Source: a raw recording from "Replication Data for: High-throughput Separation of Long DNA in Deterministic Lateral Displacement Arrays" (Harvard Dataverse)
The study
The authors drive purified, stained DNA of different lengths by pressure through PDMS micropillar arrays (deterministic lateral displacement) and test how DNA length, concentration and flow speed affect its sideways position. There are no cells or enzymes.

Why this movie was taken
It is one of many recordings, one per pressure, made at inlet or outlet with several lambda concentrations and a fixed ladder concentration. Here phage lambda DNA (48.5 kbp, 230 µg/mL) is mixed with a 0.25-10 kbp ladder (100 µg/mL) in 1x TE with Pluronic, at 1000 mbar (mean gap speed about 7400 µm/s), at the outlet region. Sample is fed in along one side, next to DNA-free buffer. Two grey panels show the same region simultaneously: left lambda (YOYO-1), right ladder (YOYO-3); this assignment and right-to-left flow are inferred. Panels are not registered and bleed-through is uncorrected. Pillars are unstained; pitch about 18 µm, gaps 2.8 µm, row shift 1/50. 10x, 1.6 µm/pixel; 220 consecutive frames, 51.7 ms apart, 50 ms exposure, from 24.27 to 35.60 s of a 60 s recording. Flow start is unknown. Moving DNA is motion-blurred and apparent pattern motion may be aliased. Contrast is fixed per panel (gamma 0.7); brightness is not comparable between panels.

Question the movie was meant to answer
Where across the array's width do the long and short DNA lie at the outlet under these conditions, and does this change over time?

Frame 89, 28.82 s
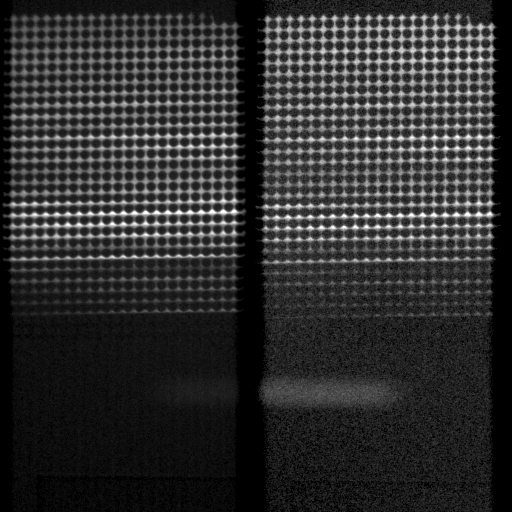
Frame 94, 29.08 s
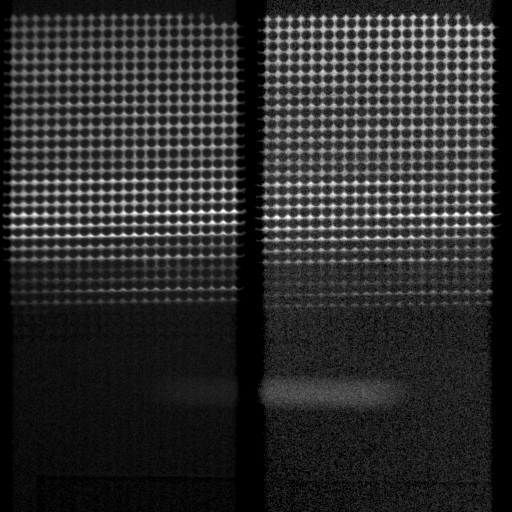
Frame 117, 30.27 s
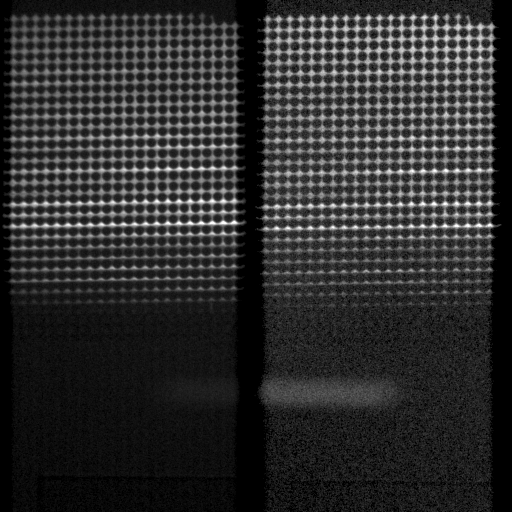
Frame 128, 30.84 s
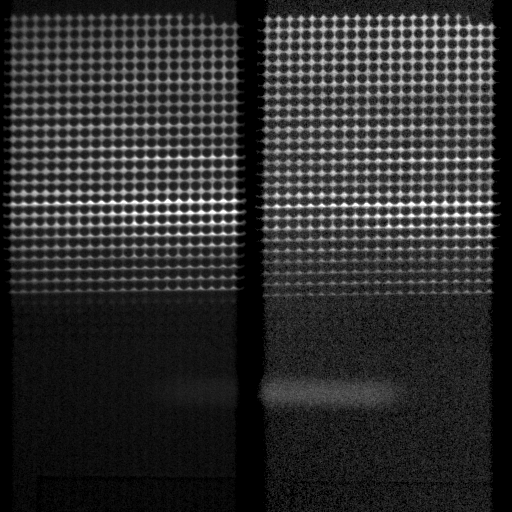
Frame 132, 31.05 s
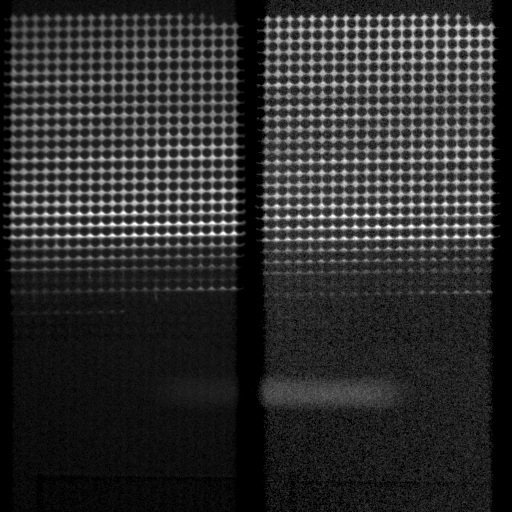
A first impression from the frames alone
Isolated streams, faint lone objects and the bright clump seem to share one outermost lane that is not clearly exceeded. Frames: the stream at 28.82 s, the isolated stream near 29.44 s, the weak pulse at 30.74 s, the lone streak at 31.05 s, the bright clump at 33.22-33.32 s, the faint streak at 33.63 s and the outer trace at 35.24-35.50 s all lie in the same lane, within about a row as read from the contact sheets, despite very different brightness. Inference: this may be a ceiling, where anything bumped all the way from the sample-buffer interface must end regardless of size. If so, the faint objects were bumped as fully as the large clump, and the main band, roughly five or more rows inside, contains lambda that was only partly bumped. The lane would then provide an internal ruler for displacement, which the summary says cannot be measured without the inlet view.

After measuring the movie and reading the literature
Outermost DNA lane sits by the channel wall
Faint streaks and a bright clump of DNA do run in the same outermost lane, but that lane lies only two pillar rows from the array's edge and is passed once in this movie and in others, so it cannot be used as a ruler for how far DNA was pushed.

Two tests the idea needs could not be run: there are no large beads, and the inlet of this run was not available. The test that could be run, looking for objects farther out, came out against a strict ceiling.

The shared lane is real. In 10 of 10 events tested, over a more than thirty-fold range of grey-level excess, the signal centres within 0.13 lane of the clump's line. The lane is occupied in 12 runs among 220 frames, and mean signal falls from 11.8 grey levels one lane inside to 2.75 here and to noise in the next. One event exceeds it: a dotted trace one lane farther out beside the clump at frames 174-175, also the strongest of 220 frames in the right panel, although bleed-through makes the panels dependent. Drift (0.05 px) and projection do not explain the lane: occupancy was measured frame by frame. The excerpt covers 11 of 60 s, so rarer objects farther out may be missing.

The ruler reading is not supported. Averaged images show the unstained pillars ending at y about 340, only two rows outside the lane. The paper states that full displacement crosses the array from one side to the other and already plots position on a 0-1 width axis. A 22.9 mm array gives 26 of about 30 lanes. Undisplaced ladder in the dilute 3000 mbar movie is about 7 lanes wide, so an object bumped fully from the interface should meet the wall before the outlet. That width is borrowed from another run.

In other movies, nine lone events at 2000-3000 mbar lie in lanes 1, 1, 2, 2, 2, 3, 4, 4 and 6 from the edge. The brightest event shares lane 2 in 3 of 4 fast movies, but lies in lane 1 in the 117 ug/mL, 3000 mbar movie. A general preference for lane 2 is therefore not shown. At 50 mbar, objects reach the edge lane in 76 of 220 frames.

My reading is that this movie's outer edge belongs to the wall region (about 60%). Its position is seen; the cause is untested. The nearest paper I opened, a DLD review, describes a sidewall effect in which critical size varies where rows end at the wall. The main rival is the tail of the fluctuating lambda band, supported by a weak correlation with the adjacent lane only. The main band, 8 lanes inside, is plausibly only partly displaced, but the lane does not prove it. What remains new is small: one movie with a sharp DNA edge two rows from the array edge.

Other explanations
1. Outer tail of the lambda band under viscoelastic fluctuations, about 25%. For: the streams are frequent and correlate weakly with the next lane in (r 0.26, shift-null 97.5% 0.19). Against: sharp fall to noise, and lone objects and a clump in the same lane; no clear correlation farther in.
2. Full bump from the sample-buffer interface (the reader's ceiling), about 8%. It would need the interface at about lane 2 of 30; the dilute stream is about 7 lanes wide. It is exceeded once here. The inlet of this run was not seen, so it is not formally excluded.
3. Chance coincidence of a few objects, about 5%. The lane is fixed by the lattice, and 12 runs agree, but neighbouring frames are one event.
4. Detection artefact, about 2%.
The claim that the main band was only partly displaced is plausible from its position, but does not follow from the lane.

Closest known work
Nearest: PMC7770818 (opened, passages), DLD review, 'Sidewall Effect': rows ending at the wall disturb the flow, critical size varies periodically, and particles zigzag where the side pillar is missing. Same: tilted rows ending at a straight wall. Differs: particles, no DNA, no named stand-off lane. Left as new: only that DNA in one movie has a sharp outer edge two rows from the array edge.
PMC11506467 (opened, passages): boundary correction in DLD for cells; critical size deviates near the edge.
PMC9611613 (source, opened): design and distributions, no lane-level edge.
PMC10893274 (opened, searched passages): DNA waves in pillar arrays, said to interfere with DLD sorting.
PMC10603618 and PMC5827740: found by search, not opened.

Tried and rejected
Strict ceiling: rejected by 1 event here and by other movies. Interface-plus-1/50 ruler: predicts a place beyond the array edge. Single smooth exponential tail: not supported. Preferred lane 2 across fast movies: my first version said the brightest clump in three fast movies shares it; counted fully it is 3 of 4 brightest and 3 of 9 lone events, so it was dropped. Correlation with the main band: weak, adjacent lane only. Artefacts: drift 0.05 px; maximum projection was used to display and to centre events, but occupancy and edge come from single frames; smoothing and the 50 ms exposure blur along the lane, not across lanes. The maximum of a gamma-coded movie means grey-level ratios are not DNA amounts. The excerpt covers 11 of 60 s, so rarer farther objects could be missed. A check gave no output and was repeated, whose slope for the main movie (-0.011) is less accurate than the clump line (-0.0146).

